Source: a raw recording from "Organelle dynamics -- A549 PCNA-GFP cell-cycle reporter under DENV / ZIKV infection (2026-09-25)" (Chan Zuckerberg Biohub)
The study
Live A549 human lung adenocarcinoma cells, endogenously tagged with PCNA-GFP (a cell-cycle reporter that marks DNA replication foci in S phase), were left uninfected or infected with Dengue or Zika virus at MOI 5 (70,000 cells seeded per well). They were imaged in 3D on the mantis correlative label-free and light-sheet microscope, with 33 fields per condition.

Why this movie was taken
It is one field of the Zika condition (well C4), part of a systematic collection that allows comparison with uninfected (C2) and Dengue (C3) wells. It was not chosen for what it shows and may be uneventful. Left: PCNA-GFP in white, an archive projection that may not span the cells' whole depth, reduced in size, gamma 0.55; the brightest parts can saturate. Right: label-free phase of the same field, one plane. 91 frames, 30 min apart, from 3 h to 48 h after infection; 0.227 µm per pixel. No channel reports which cells are infected. Bleaching, drift and focus are uncorrected. Fields of one well can overlap, so they are not independent replicates.

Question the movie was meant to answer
Do PCNA-GFP signal, nuclear appearance, cell division, cell shape or cell number change over this period in a Zika-exposed well, and if so when and in which cells?

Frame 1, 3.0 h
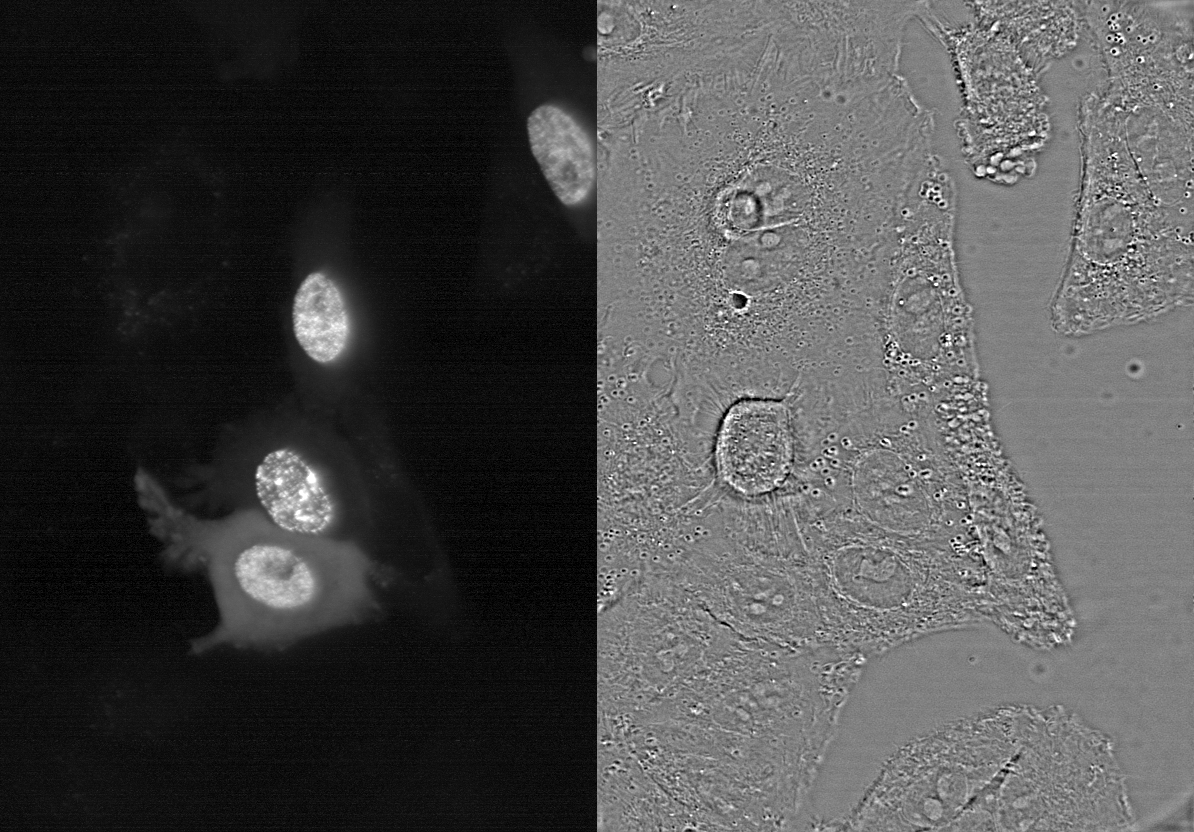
These are A549 lung epithelial cells growing as a flat, adherent, incomplete sheet. PCNA is the sliding clamp that holds DNA polymerases on the template. It is diffuse in the nucleus in G1 and G2 and gathers into foci where DNA is copied, first fine and numerous, then fewer and coarser as late-replicating heterochromatin is duplicated. Zika, a positive-strand RNA virus, replicates in the cytoplasm on remodelled ER, so any effect on PCNA would be indirect, through host stress, cell-cycle control or death. At 3 h, other work would place infected cells around entry and early translation, but nothing here identifies them.

Only four nuclei carry strong PCNA-GFP, though phase shows many more cells, so expression is uneven and most cells can be followed only by shape. One central nucleus is clearly in S phase, with bright puncta and larger clumps suggesting mid-to-late S. The nucleus above it is finely mottled, possibly early S. Its lower neighbour is more even, with a dark, probably nucleolar, region and unusually high cytoplasmic PCNA, so its phase is uncertain. A rounded cell without obvious PCNA signal is tethered by retraction fibres, consistent with mitosis, though rounding from stress remains possible. Most other cells are well spread, with visible nucleoli and granules.

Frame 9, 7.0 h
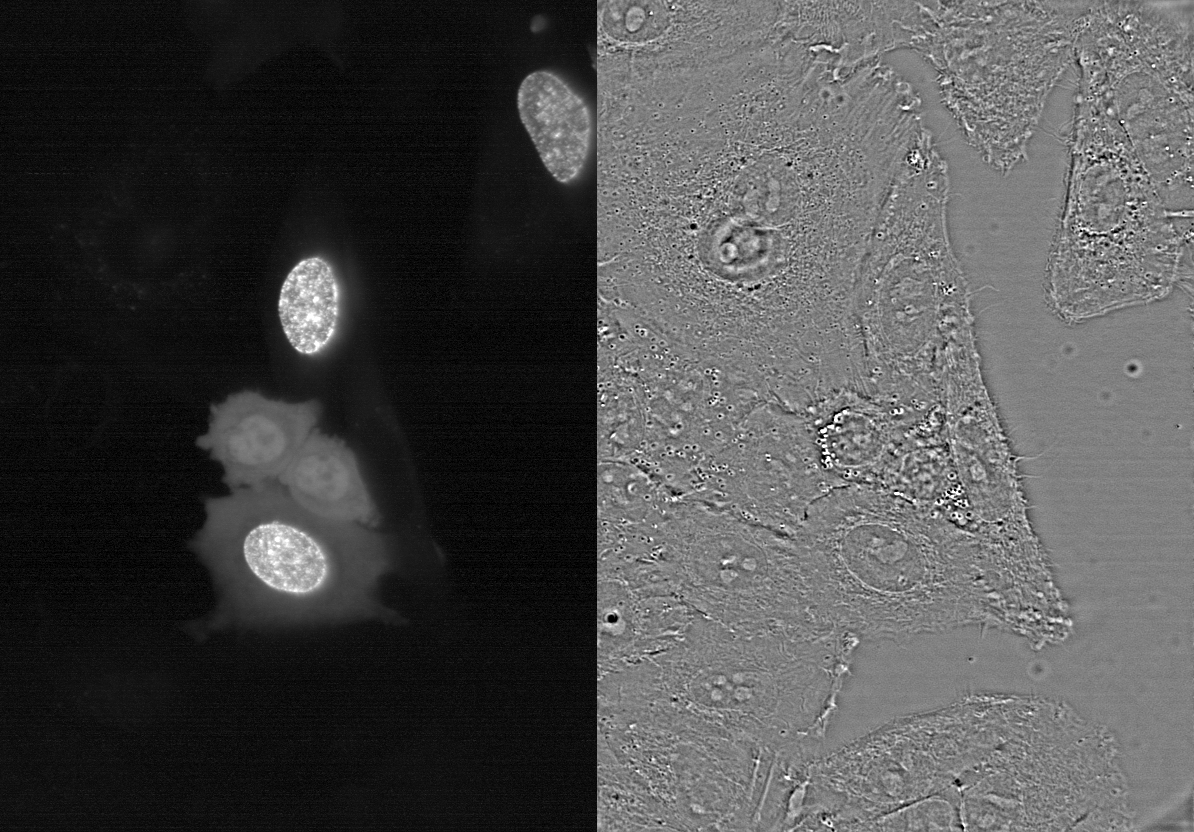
The central S-phase cell finishes replication and divides, so at least this cell in the Zika-exposed well passed late S, G2 and mitosis without arrest, though its infection status is unknown. Its PCNA foci persist at 4 h, then give way by 4.5 h to smooth nuclear signal with dark nucleoli, as clamps unload at the end of S. By 5.5 h it is round with PCNA spread throughout, consistent with nuclear envelope breakdown, and at 6 h it is two rounded daughters. By 6.5 h they are respreading, and their nuclei are modestly brighter than the cytoplasm, probably because PCNA is being re-imported in early G1.

The lower neighbour withdraws its long protrusion by 5.5 h while its fine mottling sharpens steadily into distinct puncta, so it is in S phase; no abrupt onset is seen, so it may already have been replicating at 3 h. The nucleus above and the one near the upper edge also show clearer foci, including at the nuclear rim, suggesting S progression.

The rounded cell seen at 3 h is gone by 3.5 h, replaced on the same spot by two small, freshly spread cells, which fits a completed division. Two rounded cells paired beside them at 3.5 h probably come from a second division; all have flattened by 4 h.

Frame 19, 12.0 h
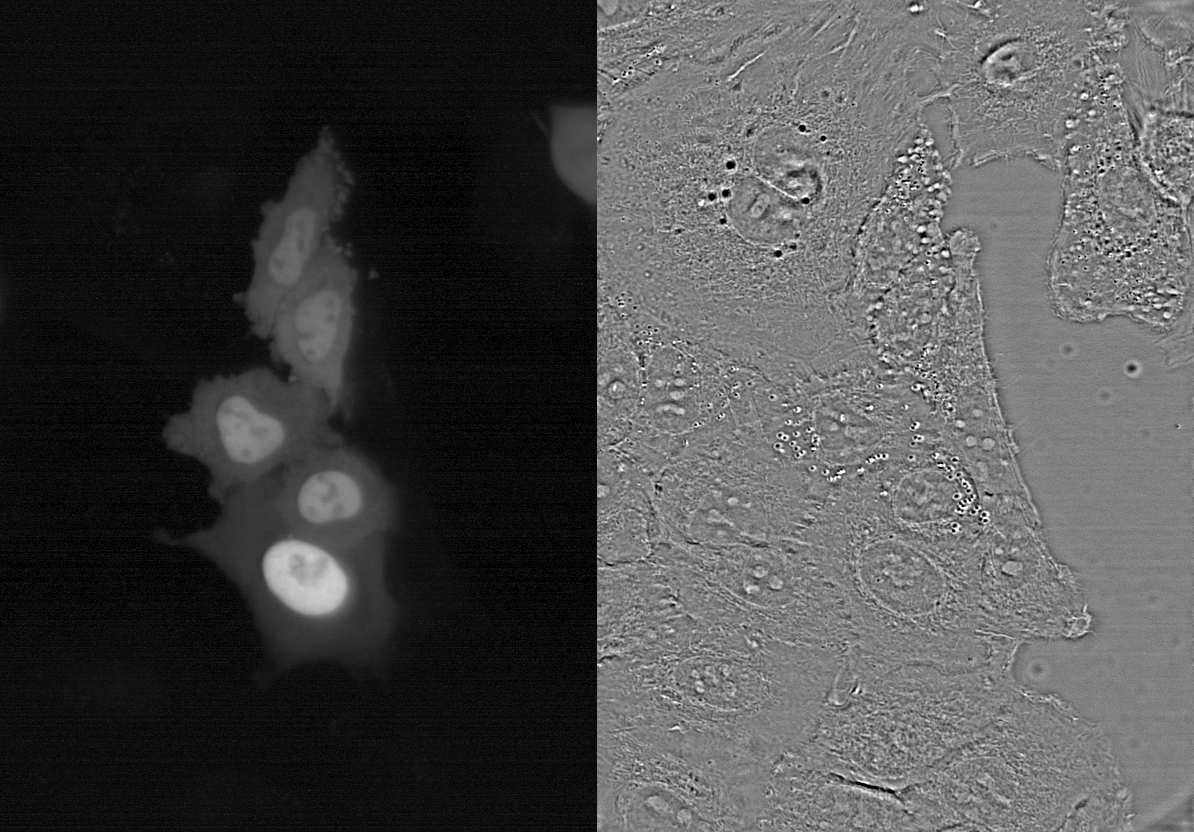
The PCNA-expressing cells keep moving through the cycle, with no sign of an S-phase block by 12 h. The upper cell's foci coarsen at 8-9 h as late-replicating chromatin is copied, and only a few remain at 9.5 h. It is round with PCNA dispersed at 10.5 h and is two daughters by 11 h, so its G2 was short. Their nuclei are re-accumulating PCNA by 12 h. The lower neighbour follows the same sequence, its foci coarsening by 10.5 h and nearly gone at 11 h, leaving the smooth nucleus expected in G2. It was already faintly mottled at the start and showed no abrupt onset of foci, so its S phase ended here but its full length, probably 7 h or more, cannot be read.

The cell at the upper edge loses its foci by 10.5 h. By 12 h it is rounded with dim, diffuse PCNA, probably in mitosis, though it is partly out of view. The first daughter pair stays free of foci while nuclear PCNA rises, consistent with G1.

A weakly expressing cell bordering the open gap rounds at 8-8.5 h and probably divides. Neighbouring cells spread into the lower gap. Infection status remains unknown.

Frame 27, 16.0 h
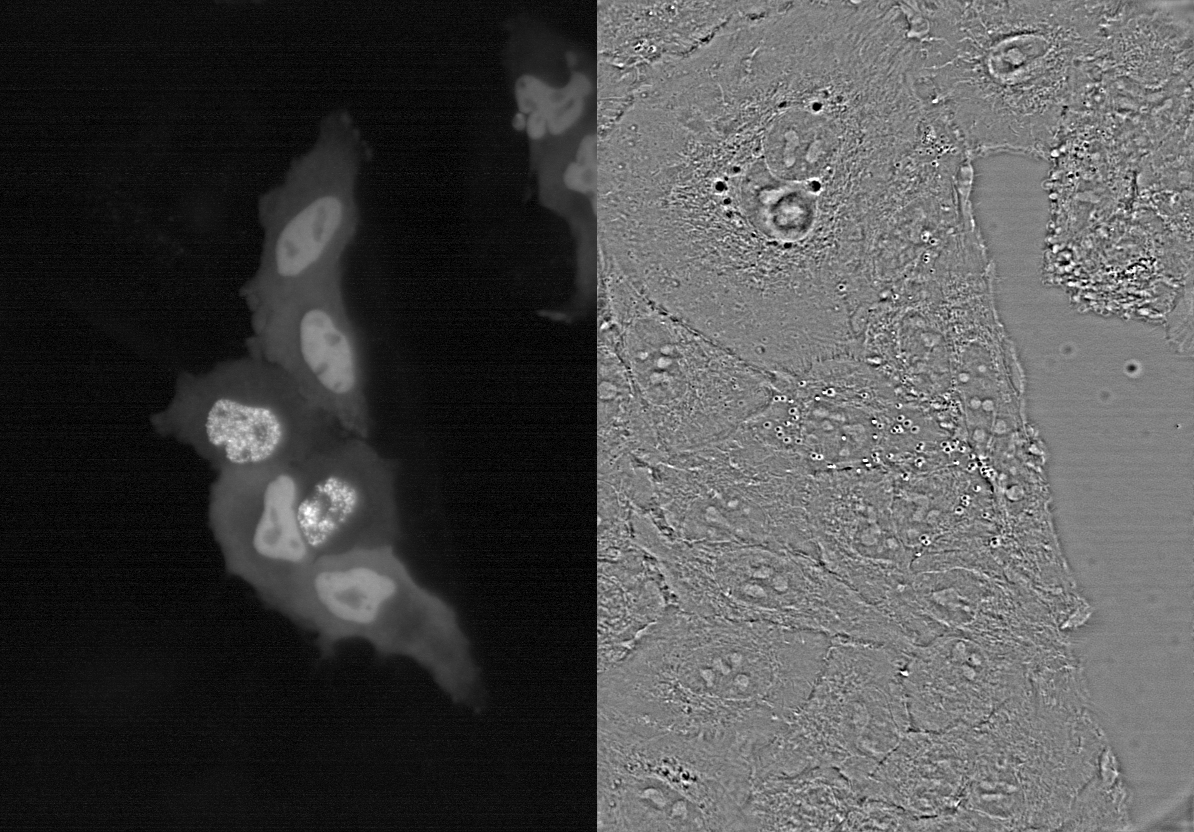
The PCNA-expressing lineage keeps cycling, and its first daughters now enter a second S phase. The lower neighbour rounds at 12.5 h with PCNA dispersed and a dark central band, probably metaphase chromosomes excluding it. By 13 h it is two daughters, so its G2 lasted roughly 1-1.5 h. Their nuclei then regain PCNA without foci, as expected in G1.

The first daughter pair loses synchrony. One is mottled at 13 h and carries bright foci by 13.5 h, about 7 h after division, in a nucleus that is already notched; its sister is faintly mottled at 15.5 h and clearly punctate at 16 h. Such sister differences are common in cultured cells and need not reflect infection. The upper pair remains in G1.

The upper-edge cell cleaves in two at 12.5 h, which confirms mitosis. One daughter nucleus becomes strongly lobed from 14.5 h, with a small PCNA-bearing body beside it at 16 h, possibly after imperfect segregation. Two PCNA-poor cells also divide: one by the lower gap is round at 13 h and a pair at 13.5 h, and one below the upper-edge daughters is round at 13-13.5 h and is replaced by two adjoining, heavily blebbed cells by 14.5 h, as cells often bleb while respreading.

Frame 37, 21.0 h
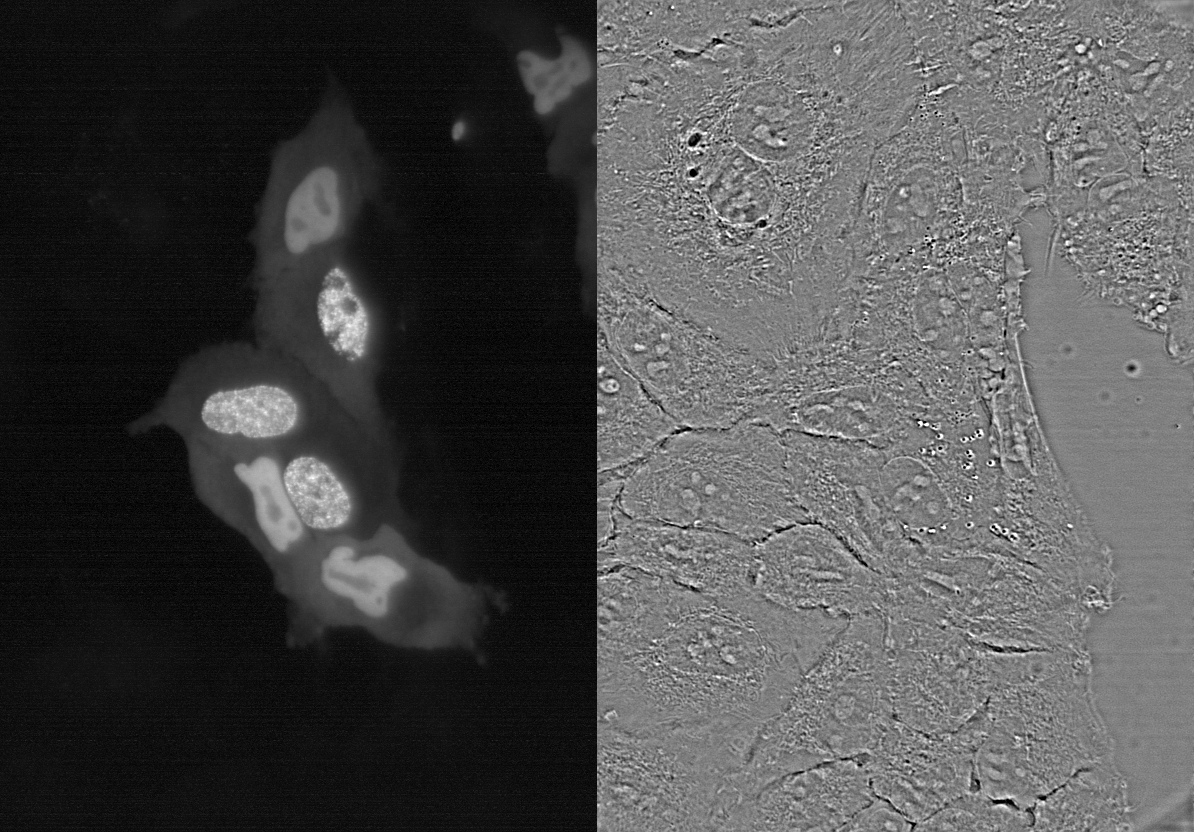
Replication keeps starting and advancing without visible arrest. Of the upper sisters, one is faintly mottled at 19.5 h and loads PCNA into bright foci by 20 h, about 9 h after division, while the other stays smooth in G1. Both first daughters remain in S phase as their nuclei enlarge and their foci become finer and more evenly spread. The first to enter has now replicated for about 8 h without a coarse late pattern.

The lower pair remains free of foci, but its nuclei become more elongated and notched, and from about 17 h a PCNA-poor zone lies against the gap-side one. Zika gathers ER into dense perinuclear compartments in other cells (PMC10754076), which might press on a nucleus; ordinary organelles, crowding or shape changes could do so here.

The small PCNA-bearing body beside the lobed upper-edge nucleus lies beyond that cell's visible cytoplasm by 18-19 h and drifts farther off. It is therefore more likely shed material or debris than a micronucleus, though the nucleus itself stays multilobed.

A PCNA-poor cell inside the sheet loses its nucleoli at 18.5 h, contracts at 19 h and is flat again by 19.5 h, apparently as two cells, so it probably divided. Neighbouring cells migrate together and bridge the gap's upper end.

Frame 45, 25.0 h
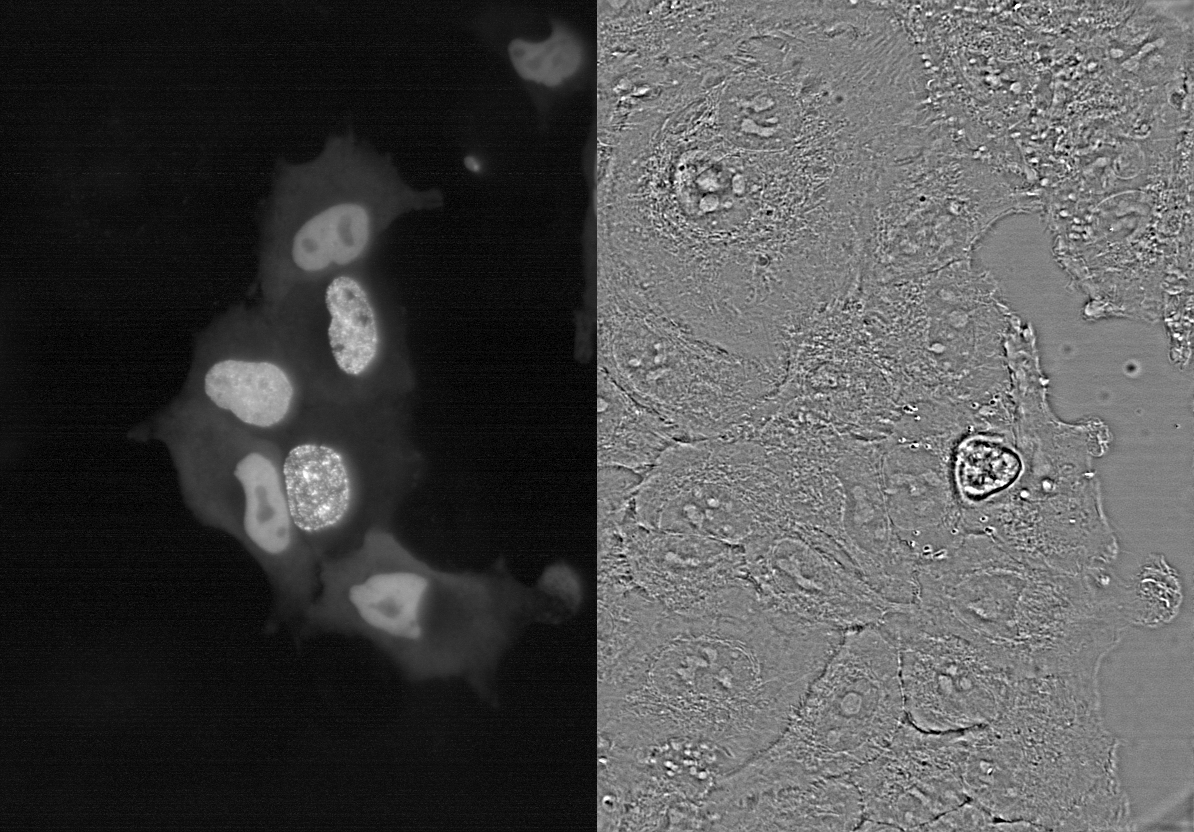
Replication now advances at different rates in the first daughter pair. One sister reaches a late-S pattern, its PCNA foci coarsening into bright clumps by 24.5-25 h, after at least 9 h of synthesis. The other loses its foci abruptly between 22 and 22.5 h, about 9.5 h after entering S and without a visible coarse stage, and then stays nearly smooth and undivided. It has probably finished S and is in a longer G2 than its predecessors, although premature clamp unloading under stress is possible. The replicating upper sister develops finer, more even foci; its sister and the lower pair show none.

The lower nuclei lose some notches, so those deformations were partly reversible. Beside one, a PCNA-poor cytoplasmic zone persists, perhaps packed organelles or a viral ER factory; shape alone cannot distinguish them. By 25 h this cell extends a rounded, ruffled, PCNA-containing protrusion into the gap.

A spindle-shaped gap-edge cell without evident PCNA abruptly becomes blebbed at 23.5 h, then a compact, refractile body by 25 h, probably through apoptosis. The gap's upper end widens. A PCNA-poor cell at the sheet's lower corner rounds on retraction fibres at 22 h and is flattening by 22.5 h, probably after mitosis. The cause of the death, including infection, remains unknown.

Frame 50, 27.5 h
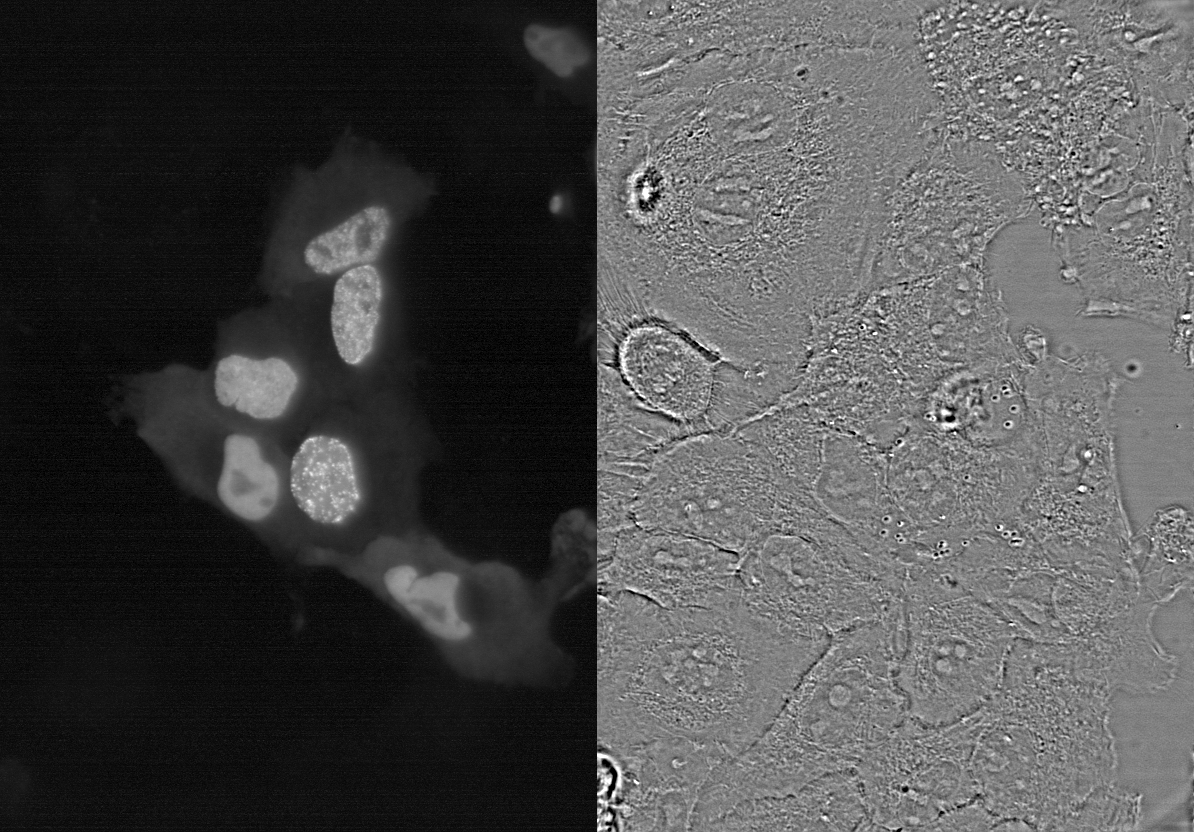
Replication starts in one more cell and nears completion in another. The upper sister that stayed in G1 loads PCNA into many foci abruptly at 26 h, about 15 h after division and 6 h behind its sister, which is still replicating. The late-S first daughter keeps coarse clumps until 27 h; at 27.5 h they dim into a weaker punctate pattern, so it is late in synthesis but not clearly finished after 11.5 h. Its sister remains nearly smooth and undivided, supporting a prolonged G2 or a stalled late state.

The lower pair still shows no foci 14 h after division. The nucleus nearer the gap bulges out a lobe at 25.5 h that persists, while the PCNA-poor zone pressing on its other side becomes rounder. In phase this zone is packed with fine granules, which suits crowded organelles or a viral ER factory better than a clear vacuole. The cell's rounded protrusion retracts by 25.5 h and similar ones return at 27-27.5 h.

The dead cell turns from a bright refractile sphere into a granular body from 26.5 h but stays compact on the sheet, so neither dispersal nor engulfment is shown. A PCNA-poor cell at the sheet's far side from the gap rounds at 27.5 h, possibly for mitosis.

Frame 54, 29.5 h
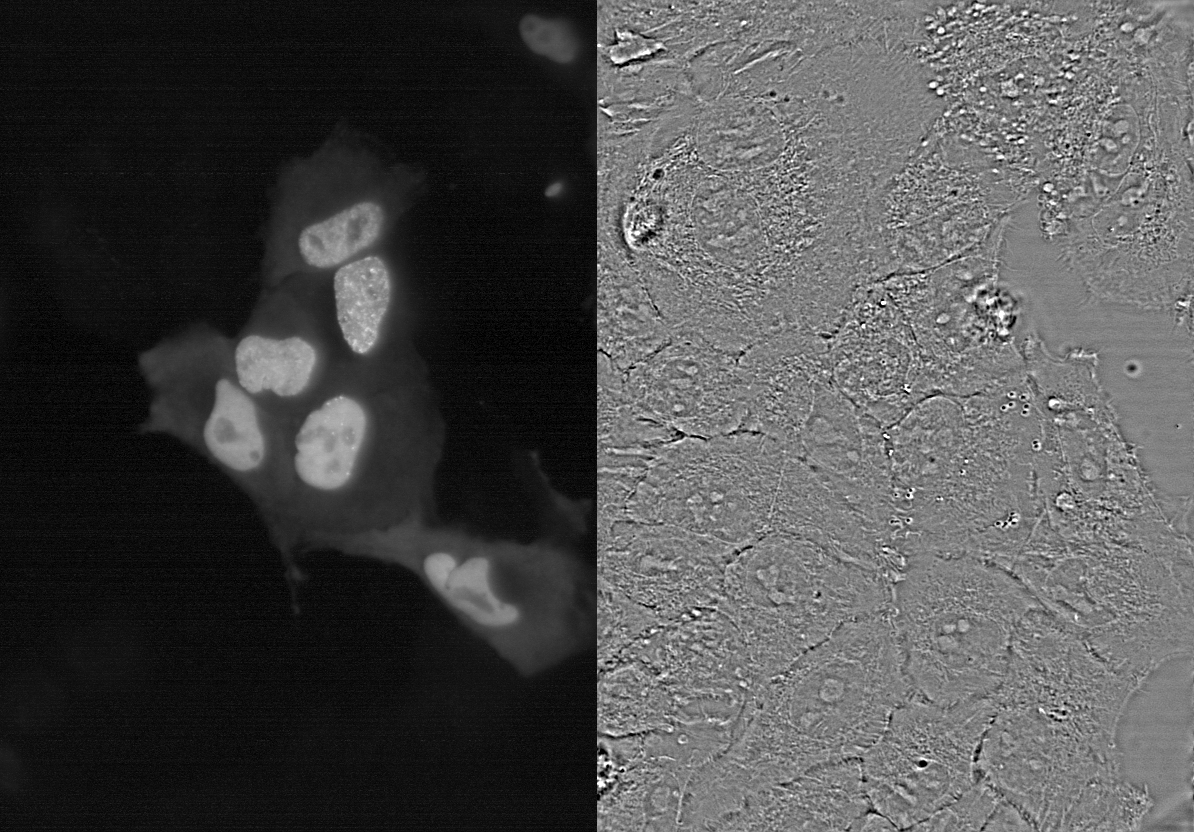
Replication now ends cleanly in the central late-S nucleus, the first daughter that entered S at about 16 h. Its foci dim further at 28 h, then PCNA gathers into large, very bright clumps at 28.5-29 h, as expected when late heterochromatin is copied. By 29.5 h the clamps have largely unloaded, leaving smooth nuclear PCNA, dark nucleoli and a few rim specks. S therefore lasted about 13-13.5 h, close to the 13-13.5 h of two nuclei in an uninfected field of this experiment, so its length alone is no sign of infection. The 28 h dip could be a pause between replication domains; neighbouring nuclei stay sharp, so focus is an unlikely cause.

Its sister remains faintly mottled and notched, and the upper pair stays in S. The lower pair shows no foci 16 h after division; the cleft in its gap-side nucleus deepens until one lobe is nearly separate.

The PCNA-poor cell rounded at 27.5 h is replaced by smaller spread cells by 28-28.5 h, supporting mitosis. Another rounds at 29 h and flattens by 29.5 h, probably also dividing. Spreading cells bridge the gap's middle. Infection status remains unknown.

